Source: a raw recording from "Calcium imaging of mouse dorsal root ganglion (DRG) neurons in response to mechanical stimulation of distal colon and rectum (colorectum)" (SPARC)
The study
The authors stimulate the colorectum mechanically (distension, mucosal shear) and chemically while imaging attached ganglia ex vivo, to characterise colorectal sensory neurons and locate them across thoracolumbar and lumbosacral DRGs.

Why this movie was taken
It is one of many recordings made across ganglia and stimuli, not chosen for what it shows. It films the L6 DRG of a female mouse, 21.7 weeks, zymosan group (not explained in the record). VGLUT2 sensory neurons express GCaMP6f (brighter when calcium rises); only a small share of them serve the colon. The stimulus, read from the file name, is fluid flow along the colorectal lining (the record gives 20-30 ml/min); onset times are not recorded. 'Lyr1' is not explained. Widefield. Top: fluorescence, reduced in size. Bottom: same field, aligned, showing each spot's rise over its baseline relative to its surroundings (black none, white 4%), lightly smoothed in space and time. It hides field-wide changes; focus shifts, movement or debris can light it up, and rings or crescents during shifts are probably dust. 175 frames, 0 to 34.8 s; one in 12 of 2100 kept, so brief events may be missed. The record's frame rate and pixel size do not fit this file; scale unknown.

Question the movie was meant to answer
Do any neurons in this ganglion change their calcium signal during the recording, and if so which, when and for how long?

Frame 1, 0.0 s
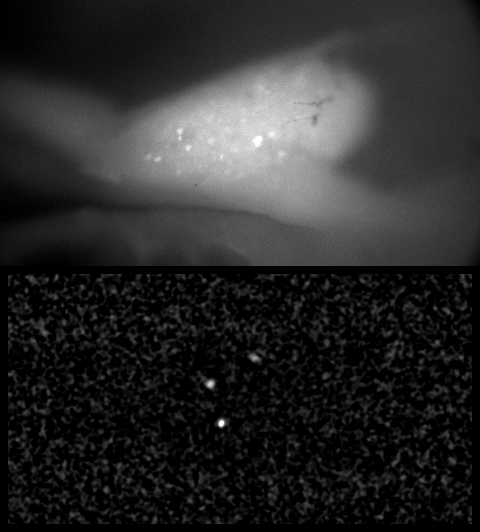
This is an L6 dorsal root ganglion, a swelling packed with sensory neuron cell bodies and tapering into nerve tissue at its ends. Each neuron sends one axon branch to the periphery and another to the spinal cord. In colonic afferents, force on the gut wall opens mechanosensitive channels at the endings. The resulting spikes can invade the soma, where voltage-gated channels admit calcium and GCaMP6f brightens. Flow along the colorectal lining should therefore recruit only neurons whose endings feel shear, probably a small minority here. Zymosan is often used to inflame the colon and sensitise such afferents, but the record does not say how it was used.

Most neurons show no distinct rise at this moment, but three separate spots within the ganglion are already above baseline. The strongest coincides with a small, distinct soma near the ganglion's lower margin, and the middle one lies over a dimmer, less sharply focused cell, so both are probably neurons. The uppermost lies where a dim soma borders a dark gap, so slight displacement could also brighten it. The calcium in the first two may reflect spontaneous firing, flow already under way, or decay from earlier activity; one frame cannot separate these. The ganglion's brightest soma shows no rise, so its brightness probably reflects high resting calcium or indicator expression. The dark branching lines are probably blood vessels.

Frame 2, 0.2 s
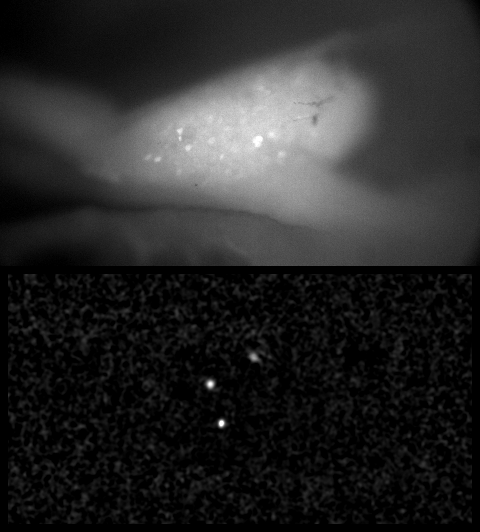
The same two neurons hold their calcium above baseline and no other neuron joins them, so activity remains confined to a few cells. Both signals, and the uncertain spot above them, stay in place while the surrounding speckle changes, which makes random noise an unlikely source. The middle cell looks slightly stronger, perhaps because further spikes are adding calcium. However, the background noise drops at the same time, as smoothing would produce at the start of a recording, so I would not call this a new response. The lower-margin neuron is at the top of the display range, but its raw fluorescence, about 5.5% above baseline, shows no further rise either.

The uppermost signal is still weaker and less compact, with faint streaks beside it. It may come from a deeper, blurred soma, or slight tissue movement may contribute. GCaMP6f typically takes several tenths of a second or longer to decay, so 0.2 s of persistence cannot separate continued firing from the tail of earlier spikes.

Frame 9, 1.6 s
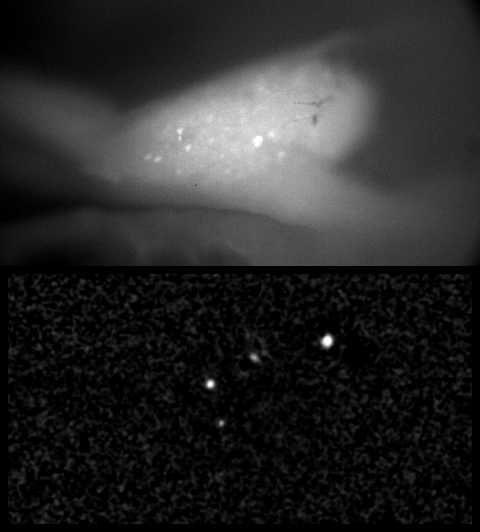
Another neuron, near the upper margin of the broad end and beyond the presumed blood vessels, is now loading with calcium. Its signal emerges faintly at about 0.6-0.8 s, climbs steeply by 1.2 s and reaches the display ceiling by about 1.4 s, some 8-9% above baseline in the raw fluorescence. A spike train would explain this, each spike admitting calcium faster than the soma clears it, although temporal smoothing stretches the rise and hides its exact onset.

Meanwhile the lower-margin neuron recovers: its raw signal falls from about 5.5% to about 2% above baseline, smoothly and with a time constant near 1.6 s, and its soma fades into the tissue. This favours the tail of earlier firing, with pumps and exchangers clearing calcium. The middle neuron stays high, probably through continued firing or slower clearance, and the uppermost signal fades only slightly.

Opposite changes in fixed cells argue against tissue movement. Such staggered timing suits independent firing or different shear thresholds; without the flow onset, neither can be chosen.

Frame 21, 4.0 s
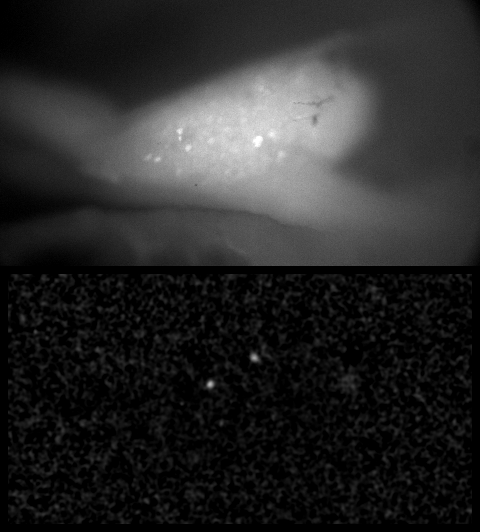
The neuron in the broad end has finished a short calcium transient: its signal leaves the display ceiling after about 2.0 s, is dim by 2.4-2.6 s and is nearly lost in the background by about 3.2 s. Such a steep fall suggests its spike burst ended near the peak, leaving pumps and exchangers to clear the calcium. The whole event lasts roughly 2.5 s, so a sustained discharge is unlikely. The lower-margin neuron also returns close to baseline.

The middle neuron behaves differently. It holds its calcium until about 2.4 s and then declines more slowly, still clearly raised at 4.0 s. That is longer than one GCaMP6f decay usually lasts, so occasional further spikes or slow clearance probably sustain it. The signal between these two cells persists and becomes slightly more compact, though its streaks leave some movement possible.

A second broad-end neuron, nearer the middle of the ganglion, produces a small, brief calcium rise at 2.8-3.2 s, about 2% above baseline, as a few spikes would. It is compact and clearly separate from the first. A diffuse patch near the far edge at 3.4-4.0 s could be a deep, blurred neuron starting to load, or a focus change.

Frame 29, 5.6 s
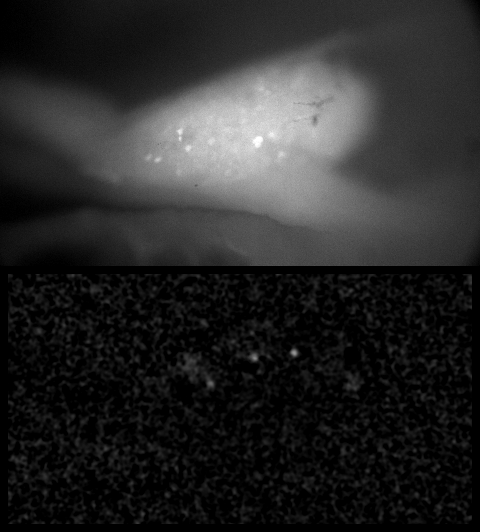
The second broad-end neuron is loading with calcium again, this time more strongly: its compact signal is absent at 4.8-5.0 s, faint by 5.2-5.4 s and clearly stronger now. It lies exactly where the small rise at 2.8-3.2 s appeared and well away from the cell that fired at 1.4 s, so at least two broad-end neurons are active. A fresh spike burst would explain the rise.

The ganglion and the tissue beside it also jolt slightly at 5.2 s, as this neuron starts to rise. A smoothly loading, fixed soma is not what such a small shift would produce. Similar jolts come at about 5-6 s in the other two flow recordings of this ganglion, so flow may have started here and driven the cell, although no onset is recorded.

The middle neuron keeps losing calcium and is now only modestly above baseline, so its firing has probably slowed or stopped, with clearance prevailing. The signal between these neurons also weakens, but persists.

The diffuse patch near the far edge lingers without becoming a compact soma. A broad patch appears beside the middle neuron at 5.4-5.6 s, just after the jolt. Darkened tissue beside both keeps displacement possible, although deep, blurred neurons could do the same.

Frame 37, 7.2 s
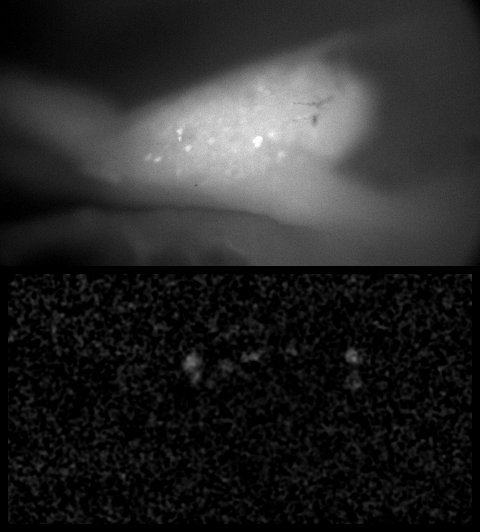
The second broad-end neuron completes a brief calcium transient. It peaks around 5.8-6.2 s at about 4.5% above baseline, is clearly raised until about 6.8 s and is a faint remnant by 7.2 s, so the event lasts roughly 2 s. Like the first broad-end cell's transient, it fits a short spike burst followed by clearance. The middle neuron has now nearly lost its compact signal, ending a slow decline of several seconds. The spot between these neurons smears into a streak, which weakens the case for a single soma.

The broad patch beside the middle neuron fills within about 0.6 s, levels off by 6.0 s and becomes more compact. It stays raised while the ganglion drifts back from its jolt, which favours a deep, blurred neuron over displacement. A patch lights at this same place in other recordings of this ganglion, which also fits a cell, though fixed tissue structure could do so too. A second patch, near the ganglion's far edge, appears at about 6.0-6.4 s and grows more slowly. It emerges where tissue was dark at 5.6 s, so slight movement or refocusing remains at least as likely there.

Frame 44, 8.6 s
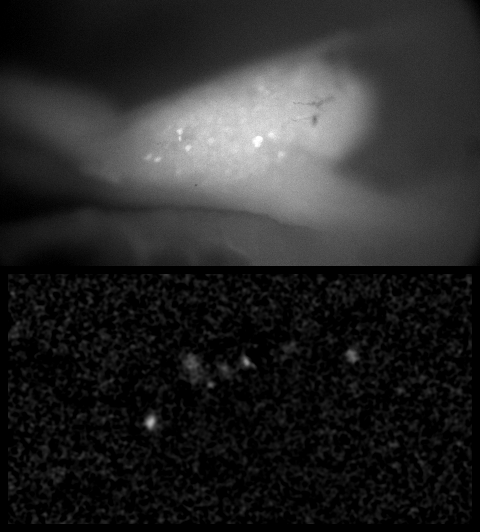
A neuron near the ganglion's tapering end is now loading with calcium, most likely from a fresh spike train. Its signal is weak at 7.4 s, clear by 7.6 s and strong by 8.0 s, then edges up to 8.6 s without starting to fall, so entry still matches or exceeds clearance. The compact signal stays put at a pair of distinct, bright somata, which makes it the most secure response of this interval. It lies far from the lower-margin neuron, so it is a new recruit.

The middle neuron also begins to reload: a small, compact spot returns at its soma at 8.4-8.6 s, after its earlier calcium had almost cleared. A few new spikes would explain this.

The broad patch beside it changes little, and the far-edge patch loses its faint neighbour. The streak between the middle neuron and the second broad-end neuron sharpens into a brighter, tailed spot in a slightly different place, which favours movement over a firing soma.

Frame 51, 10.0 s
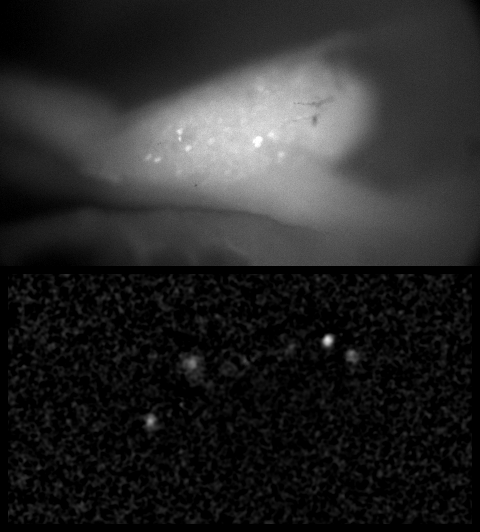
The first broad-end neuron fires what is probably another spike burst. Its calcium signal is barely visible at 8.8 s, compact by 9.0 s and near the display ceiling from 9.6 to 10.0 s, with no decline yet. It lies at the same place as the transient that peaked at 1.4 s, so one neuron is bursting again after about 8 s, either spontaneously or under new drive. The second broad-end neuron, which fired at 5-7 s, does not repeat its compact rise.

The neuron near the tapering end has passed its peak: its signal holds until about 9.2 s, then dims but remains raised at 10.0 s. Its firing has probably slowed, so clearance now exceeds entry, about 2.5 s after onset. The middle neuron's new transient is small and short, peaking at 8.8 s at about 2% above baseline and mostly cleared by 10.0 s, as a few spikes would produce.

The tailed spot fades in place and is nearly gone by 10.0 s, leaving its origin unclear. The broad patch beside the middle neuron gains a brighter centre, slightly favouring a deep soma, while the far-edge patch barely changes.

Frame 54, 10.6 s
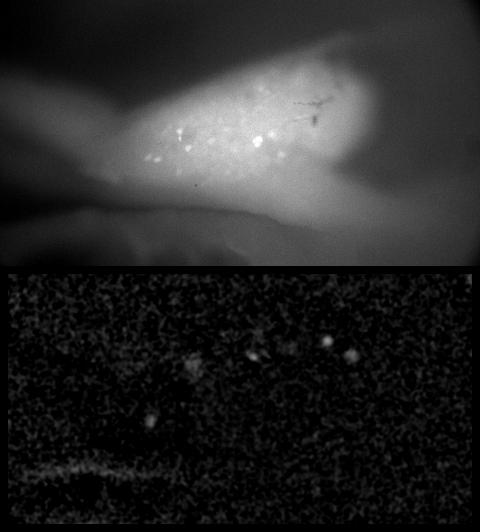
The first broad-end neuron is now clearing the calcium from its second burst. Its signal still holds at 10.2 s, dims by 10.4 s and is well below its peak at 10.6 s, so spiking has probably slowed or stopped and pumps and exchangers now outpace entry. This rise-and-fall resembles its first transient. The neuron near the tapering end keeps declining more slowly, about 3 s after onset.

At 10.6 s a band begins to light up along the edge of the separate tissue below the ganglion. A signal that follows a tissue border is mechanical or optical rather than neuronal. Both neurons were already dimming by 10.4 s, before the band appeared, so it cannot explain their recovery.

A small spot grows from 10.2 s beside a dim soma between the vessels and the broad patch, while the ganglion drifts slightly. Its paired streak makes soma displacement more likely than calcium entry. The broad patch weakens and blurs, while the far-edge patch persists; neither is a secure response.

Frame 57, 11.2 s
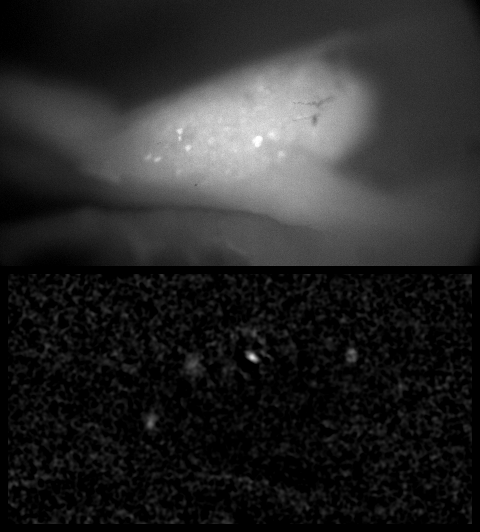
The first broad-end neuron finishes clearing the calcium from its second burst: its signal dims through 10.8 s, is weak at 11.0 s and is nearly lost in the background by 11.2 s. The event lasts about 2.4 s, close to this cell's first, which fits repeated short spike bursts. The neuron near the tapering end hardly falls further and is still at about half its peak almost 4 s after onset, so occasional spikes or slow clearance probably sustain it.

A broad shadow crosses the preparation. The raw fluorescence drops by up to 13% around the tapering end at 10.8 s, then across the middle of the ganglion at 11.0 s, and recovers by 11.2 s. Something passing through the light path, such as a bubble or debris, explains this better than any change in the cells. The band along the separate tissue's border rises and fades with it, so it is optical, and so is the tapering-end neuron's brief dip at 10.8 s. The small spot beside the dim soma keeps brightening as the shadow leaves, but its dark rim and paired streaks still favour local displacement or debris over calcium entry. The far-edge patch changes little.

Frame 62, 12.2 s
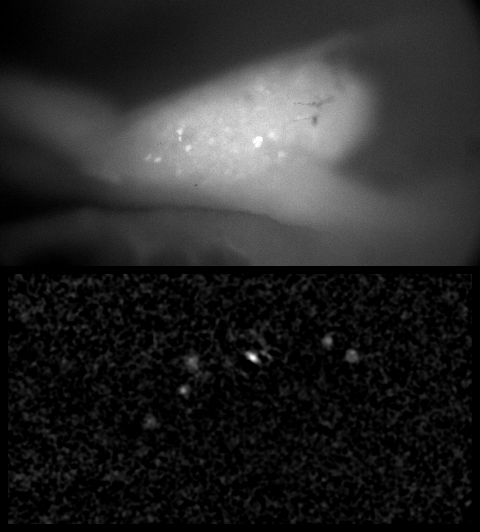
The first broad-end neuron fires what is probably a third and smaller spike burst. Its calcium signal is faint at 11.4 s, clear by 11.6 s, highest at 11.8-12.0 s and already falling at 12.2 s, without reaching the level of its second. All three rises sit at the same soma, so the gap between its onsets has shortened from about 8 s to under 3 s, which could reflect growing excitability or drive.

A small, compact signal also emerges among the bright somata toward the tapering end, faint at 12.0 s and distinct at 12.2 s. It is probably another neuron starting to load, though its course is not yet known. The earlier responder near that end continues to clear calcium slowly and is still at about two-fifths of its peak almost 5 s after onset.

The tissue-border band is gone by 11.4 s, yet the spot with the dark rim persists almost unchanged, so it still looks like displacement or debris. The far-edge patch is rounder but remains uncertain.

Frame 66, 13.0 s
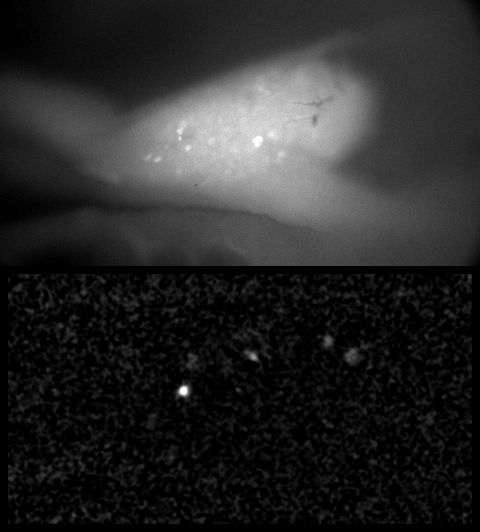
A neuron in the cluster of bright somata toward the tapering end is now filling strongly with calcium, confirming the faint rise at 12.2 s as a response. Its compact signal climbs at each step, reaches the display ceiling by about 12.6-12.8 s and is still broadening slightly at 13.0 s, so entry has outpaced clearance for about a second; a sustained spike train would do this. The raw fluorescence gains a new bright cell at the cluster's edge, which supports a real soma. The earlier responder nearby has almost recovered, about 5.5 s after onset, so these two cells peak at different times.

The first broad-end neuron clears its third rise until 12.6 s, then recovers somewhat by 12.8-13.0 s. A few extra spikes could explain this; the far-edge patch changes too little to suggest a focus shift.

The dark-rimmed spot and the broad patch both fade while the new responder rises, so field-wide movement is unlikely to have produced its signal.

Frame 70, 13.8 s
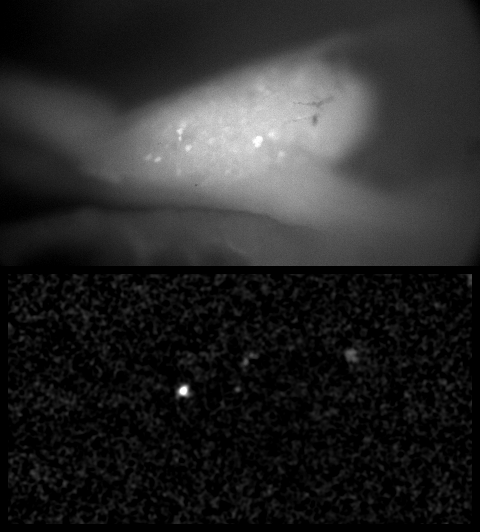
The neuron in the bright cluster toward the tapering end keeps its calcium high, now about 1.8 s after its rise began. Its panel signal stays compact and at the display ceiling, and its raw fluorescence is flat at about 7.5% above baseline, so no decay is hidden above the ceiling. The brief transients in the broad end were already dimming by this stage, so this cell is probably still firing, with spike-driven entry matching clearance.

The first broad-end neuron clears its small secondary rise, fading from 13.2 s to near background by 13.6 s, as a few extra spikes would predict. The far-edge patch persists with little loss.

The dark-rimmed spot dims and breaks into two fragments by 13.8 s, behaviour more like shifting tissue or debris than a soma. A tiny spot between it and the active neuron at 13.6-13.8 s is too faint to call.

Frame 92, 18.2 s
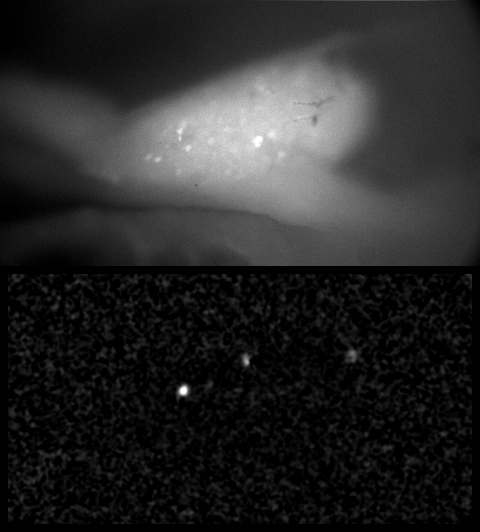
The neuron in the bright cluster toward the tapering end is sustaining a high calcium load, now about 6 s after its rise began. Its signal stays compact, fixed and at the display ceiling, but its raw fluorescence sags gently, from about 7.5% to about 6.7% above baseline, and the saturated core shrinks a little. Clearance after a single burst would have taken far more by now, so repeated or tonic firing probably keeps calcium entering at a slightly falling rate. Steady flow driving a slowly adapting ending could do this, as could spontaneous discharge.

The middle neuron produces another small calcium transient at about 17.2-18.2 s, roughly 1.6% above baseline and compact at its own soma, as a few spikes would. The first broad-end neuron shows no further burst. The wider sampling could miss a small one, but not easily a 2 s transient, so its bursting has probably paused.

The fragmented spot between the vessels and the broad patch gathers into one elongated spot and brightens from about 16.8 s. A soma loading slowly is now somewhat more plausible, though local displacement remains possible. The far-edge patch persists without a clear transient, more like a stable offset than firing.

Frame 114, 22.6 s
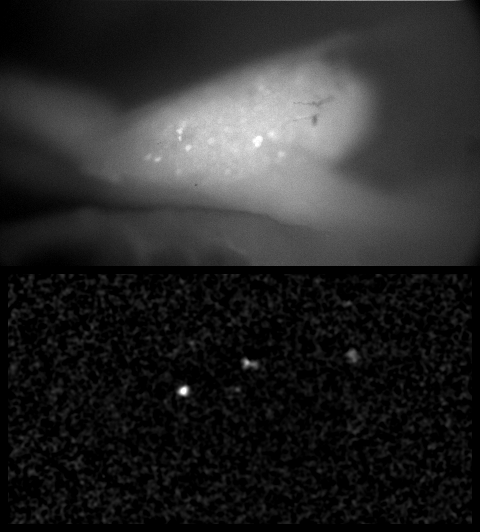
The neuron in the bright cluster toward the tapering end is still holding its calcium high, now more than 10 s after its rise began. Its signal stays compact and at the display ceiling, and a bright point still marks the cluster's edge in the raw fluorescence, now about 6% above baseline, roughly a fifth below its peak. This lasts several times as long as the transients in the broad end, whose calcium clears within a second or two, so ongoing firing remains the likeliest explanation and the slow sag suggests a gradually falling spike rate. Very slow clearance is less likely but possible. A slowly adapting afferent under steady flow would behave this way, but so would a spontaneously active cell.

No neuron in the broad end shows a new burst, so the pause there now spans about 9 s.

The elongated spot near the vessels turns into a two-lobed streak from 19.6 s. A fixed soma should not change shape like this, so the slow loading suggested at 18.2 s now looks less likely than displacement or debris. The far-edge patch stays steady, without a transient.

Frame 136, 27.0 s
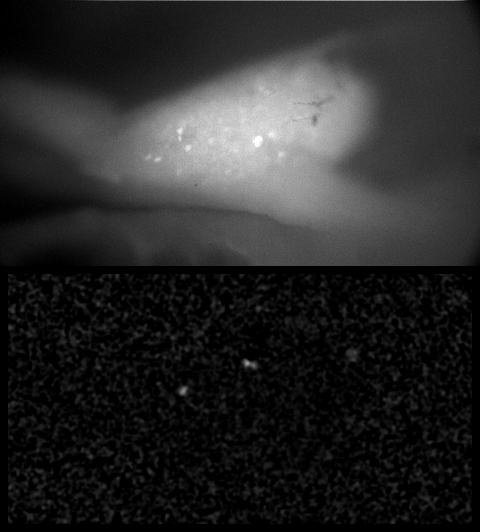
The long-active neuron in the bright cluster toward the tapering end is losing calcium faster, so its firing has probably slowed sharply or stopped and clearance now exceeds entry. Its signal stays at the display ceiling until about 24.0 s, narrows by 24.8 s, falls below the ceiling by 25.2-25.6 s and is modest but still raised at 27.0 s, about 15 s after onset. In the raw fluorescence the gentle sag steepens at about 24 s, from about 6% to about 2.5% above baseline. The signal fades smoothly in place while the nearby two-lobed streak only fluctuates, which makes a focus change unlikely.

The fall takes roughly 3 s, longer than in the broad-end transients. Firing that tapers off, as when an ending adapts or flow weakens, would explain this. A large calcium load cleared slowly fits too.

No new burst is evident in the broad end, extending its pause to about 13 s. The far-edge patch starts to fade after 26.4 s, without any transient.

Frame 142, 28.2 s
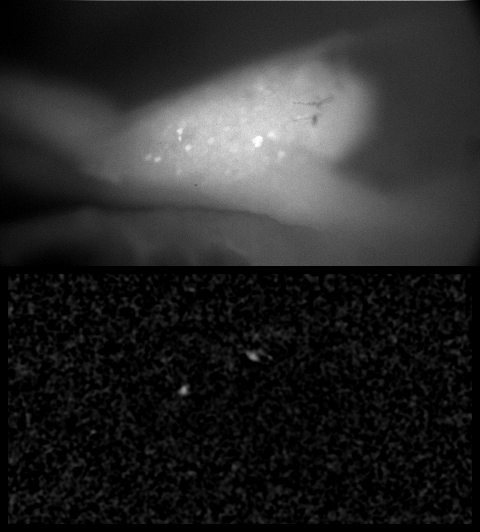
The neuron in the bright cluster toward the tapering end has stopped losing calcium and now sits on a low plateau, about 16 s after its rise began. Its signal dips slightly by 27.4-27.6 s, then regains a little from 27.8 to 28.2 s, still compact and in place and far below its earlier peak. Clearance alone should keep lowering it, so occasional spikes probably supply the remaining entry. The small upturn is not secure, because it coincides with changes elsewhere that look mechanical or optical.

The two-lobed streak near the vessels fades by 27.6 s and is replaced from 27.8 s by a tailed spot shifted toward the ganglion's upper edge, back where the uppermost spot lay at the start. A fixed soma cannot relocate like this, so debris, dust or local displacement is now the stronger reading. The far-edge patch finishes a gradual fade by about 28.2 s, which favours a focus or position offset over a neuron's calcium load. The broad end shows no new burst.

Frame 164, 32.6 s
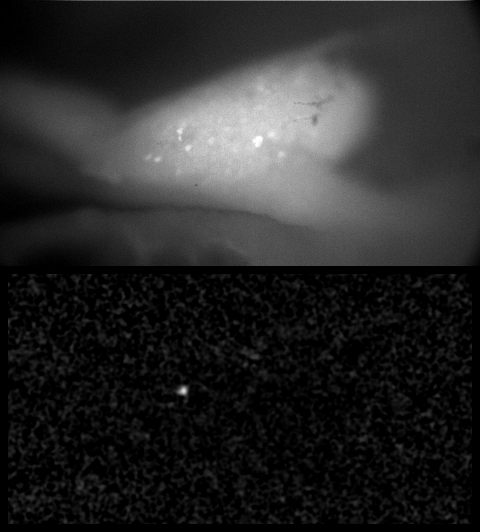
The neuron in the bright cluster toward the tapering end is taking up calcium again, most likely because its firing has picked up before it fully recovered. Its signal is slightly dimmer at 29.0 s, so the small upturn at 28.2 s did not last. It then climbs from about 29.2 s, peaks close to the display ceiling at about 31.2 s, some 5% above baseline, and is a little lower but still high at 32.6 s. This second rise takes about 2 s, slower than the first, and the signal stays smaller than during the long plateau, so a modest increase in spike rate fits better than a return to the earlier discharge. Renewed entry also shows that the cell was not merely clearing its first load. Stronger flow or intrinsic bursting could be the drive.

The spot near the vessels keeps changing shape and is only a trace by 32.6 s, so a shared focus shift is unlikely to explain the neuron's rise. The first broad-end neuron shows only a faint, brief rise near 32 s, too weak to call, so the broad end has had no clear burst for about 19 s.

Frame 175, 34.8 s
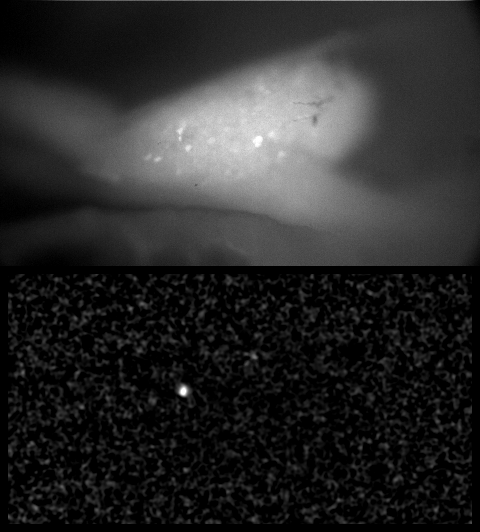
The neuron in the bright cluster toward the tapering end is still loading calcium as the recording ends, so its firing has probably intensified again. Its signal dips slightly until about 32.8-33.0 s, strengthens by 33.4 s, reaches the display ceiling by about 33.6-34.0 s and stays there to 34.8 s, while a bright point returns at the cluster's edge in the raw fluorescence. At about 6.5% above baseline it is back near the level of its long plateau, so a return toward its earlier strong discharge now looks plausible. The two-step climb, about 5 s from its start, suggests spiking that builds in phases. One cell alternating between long active phases and partial recovery could reflect changing flow or intrinsic bursting; without stimulus times, neither can be chosen.

The coarser speckle at 34.8 s is probably less smoothing at the last frame. The trace near the vessels stays faint, and no clear burst is evident in the broad end, quiet for about 21 s.

